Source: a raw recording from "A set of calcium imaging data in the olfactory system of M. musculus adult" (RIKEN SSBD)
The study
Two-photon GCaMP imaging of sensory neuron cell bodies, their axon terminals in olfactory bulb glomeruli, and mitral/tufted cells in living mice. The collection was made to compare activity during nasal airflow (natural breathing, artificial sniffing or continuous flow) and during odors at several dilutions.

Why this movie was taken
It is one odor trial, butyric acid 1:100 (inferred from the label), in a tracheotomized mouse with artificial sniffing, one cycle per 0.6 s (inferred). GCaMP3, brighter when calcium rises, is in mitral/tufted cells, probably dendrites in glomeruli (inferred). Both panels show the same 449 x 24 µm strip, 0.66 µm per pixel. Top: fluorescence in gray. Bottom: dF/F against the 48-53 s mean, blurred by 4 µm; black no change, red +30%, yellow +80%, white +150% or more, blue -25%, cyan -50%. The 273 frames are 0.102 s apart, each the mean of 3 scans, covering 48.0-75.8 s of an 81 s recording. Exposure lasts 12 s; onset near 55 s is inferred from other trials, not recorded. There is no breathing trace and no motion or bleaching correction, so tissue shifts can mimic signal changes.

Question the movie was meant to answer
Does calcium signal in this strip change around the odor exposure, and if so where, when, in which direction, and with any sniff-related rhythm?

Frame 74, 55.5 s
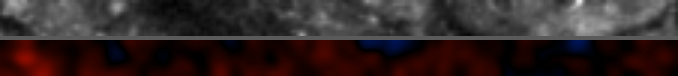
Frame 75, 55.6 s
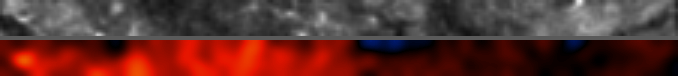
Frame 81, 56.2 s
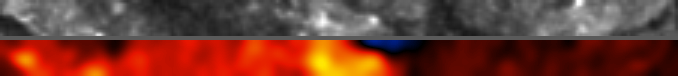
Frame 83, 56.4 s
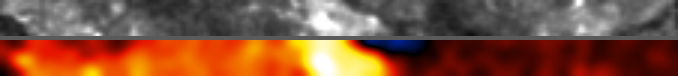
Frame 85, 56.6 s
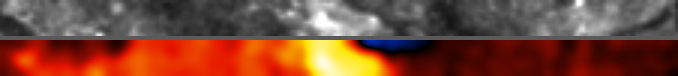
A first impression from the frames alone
Response order reverses and gain diverges between the first and second odor sniff. At 55.6 s the dim stretch and near-end tufts are already raised while the middle tufts beside the far half lag. At 56.2-56.4 s the middle tufts rise first and go from about 70-80% to about 150%, while the dim stretch only regains about 50%. The notes report this in four trials. Inference: a glomerular timing code would not be fixed from sniff to sniff, so a readout based on relative latency would change after 0.6 s. Facilitating input, depression in the dim stretch, shifting inhibition or residual calcium combined with GCaMP3 nonlinearity could each contribute. Residual calcium can enlarge the second peak but does not readily reverse the order.

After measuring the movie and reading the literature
First-sniff response order flips on second sniff
In a mouse's smell centre, in four of four trials of one odor, a dim stretch began to brighten about a tenth of a second before neighbouring bright tufts on the first sniff but slightly after them on the second, though the later peaks did not swap order.

What cannot be tested comes first: one odor, one dilution, one field, probably one animal; no airflow trace and no imaging of sensory terminals. Cause and cell type remain open.

When butyric acid reaches this strip of olfactory bulb, the near end brightens first, then a dim stretch about 0.1 mm long, then a bright group of middle tufts. On the first sniff the tufts trail the dim stretch by 69-108 ms. On the second they lead it by 36-53 ms, in 4 of 4 trials. Tuft signal roughly doubles in three trials (about 65 to 130%) and rises from 95 to 140% in the fourth, while the dim stretch does not exceed its first response.

The raw frames agree: the steepest rise comes later in the tufts on sniff 1 and one frame earlier on sniff 2, 4 of 4. The peaks do not: on sniff 2 they coincide in two trials and the tufts are later in two. The second-sniff lead is below one frame, and its sign disappears under extreme unequal calcium decays, although the shift between sniffs stays above 0.1 s. So the shift is firmer than the reversal.

Most of the change is in the dim stretch. It repeats after 0.71-0.73 s, against a 0.60 s sniff; the tufts repeat after 0.56-0.61 s. If diffuse background is subtracted, the tufts also advance, so assigning the change to one partner is not absolute.

Could processing have made this? Clipping did not: never-clipped pixels show it in 4 of 4. Tissue shift is small. In 6000 simulations with fixed latencies, unequal decay and gain, averaging, bleed and nonlinearity, the sign alone flipped in 12%, but the full pattern with a long dim interval never appeared.

The best reading is unequal fast adaptation: one region weakens and is delayed while its neighbour is boosted. Mitral/tufted responses are already known to become smaller and later after one sniff (PMC4672005), and neighbouring glomeruli may adapt or facilitate over inhalations (PMC8059884). I did not find this crossover described, but its delay far exceeds those medians, and the order drifts back later (11 of 16 lags positive at sniffs 5-8) although the dim stretch stays weak. A special first sniff, with odor just arriving, is not excluded.

The coding claim is therefore only partly supported: onset order differs between the first two sniffs here, but this is a transition at odor start, not shown to be a general timing rule. The likely source paper (Iwata et al. 2017, named) could not be read. Faster scans with a recorded airflow trace would settle the order.

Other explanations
1. Fixed latencies plus residual calcium, unequal gain, unequal rise and decay, nonlinearity, clipping, three-scan averaging and signal bleed. In 6000 simulated cases the sign alone flipped in 12.4% (5.9% of those with a sniff-1 lag above 60 ms), so the sign alone is not decisive. A lag above +60 then below -30 ms occurred in 0.22%, and together with a dim interval above 700 ms in 0 of 6000 (simulated 99th percentile 640 ms). As sole cause: about 8%.
2. Background mixing. Subtracting the dim signal from the tufts strengthens the reversal: sniff 1 +125 to +174, sniff 2 -61 to -92 ms, 4 of 4. But tuft-specific half-rises are then only about 0.45-0.53 s apart, so the tufts would also have moved earlier. This changes which region moved, not the change in relative timing. About 10% that it alters the conclusion.
3. Special first sniff: sharp odor front or unusual odor arrival in the pump cycle. First responses and extrapolated tuft clock covary, favouring a locked phase, but phase varied over only a quarter of a cycle. Not excluded; about 20%.
4. Motion, saturation, frame phase: shift at most about 0.4 px, never-clipped pixels give the same result, and the sniff is 5.87-5.89 frames. About 2%.
5. Sniff-2 inhibition cutting the early part of the dim response: compatible, a sub-form of the main explanation, not separable here.

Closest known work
Nearest: PMC4672005 (opened), spikes of mitral/tufted cells in awake mice. Same: responses change abruptly after the first sniff, smaller and delayed, like a lower concentration. Differs: single units, median delays 4-24 ms, no crossover between neighbouring regions in the passages read. Left as new: a roughly 105-130 ms delay in one region beside a facilitating neighbour, so that rise order crosses over, in one field.
PMC8059884 (opened): glutamate onto mitral/tufted dendrites, artificial inhalation. Same: facilitating, adapting and suppressive responses over successive inhalations; patterns decorrelate with time. Differs: amplitude indices, no order reversal in the passages read; in awake mice latency differences were consistent across repeated inhalations (its Fig. 5A caption text), which cuts against generalising this case.
PMC8578712 (opened): first- and second-inhalation effects of blocking presynaptic inhibition; passages read give latency for the first inhalation only.
PMC3610170 (opened): amplitude falls with sniff number around one fixed sniff-triggered shape; this case departs from fixed timing.
PMC6306510, PMC6325545, PMC6397952 (opened): effects of sniff speed, concentration or concentration step, not this crossover.
PMC6597857 (opened): single-inhalation latencies.

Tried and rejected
Raw half-rise windows for the dim stretch at sniff 2 started on the decay of sniff 1 and failed in three movies (zero-amplitude entries); replaced by deconvolution and a two-transient fit. Some fitted amplitudes hit their bounds, so only intervals and residuals are used. In that fit a fixed sniff period raises the dim residual from 1.4-2.7 to 4.2-6.3 points; it hardly changes tuft2, but also worsens the middle tufts in main and _5 (2.8 to 3.9, 2.5 to 3.7).
A reversal of peaks is rejected (0 of 4). A reversal sustained through the exposure is rejected (11 of 16 later lags positive). A sign independent of decay is rejected (extreme unequal decays remove it). A small first simulation kept the fixed lag positive; the wider one showed the sign alone can flip but not the full pattern. First-response time does not consistently predict the interval (rho -0.34 to -0.70). An earlier draft of mine gave the strip pixel as 0.66 µm; that is the enlarged pixel, the native one is 1.99 µm, so the dim stretch is about 103 µm.

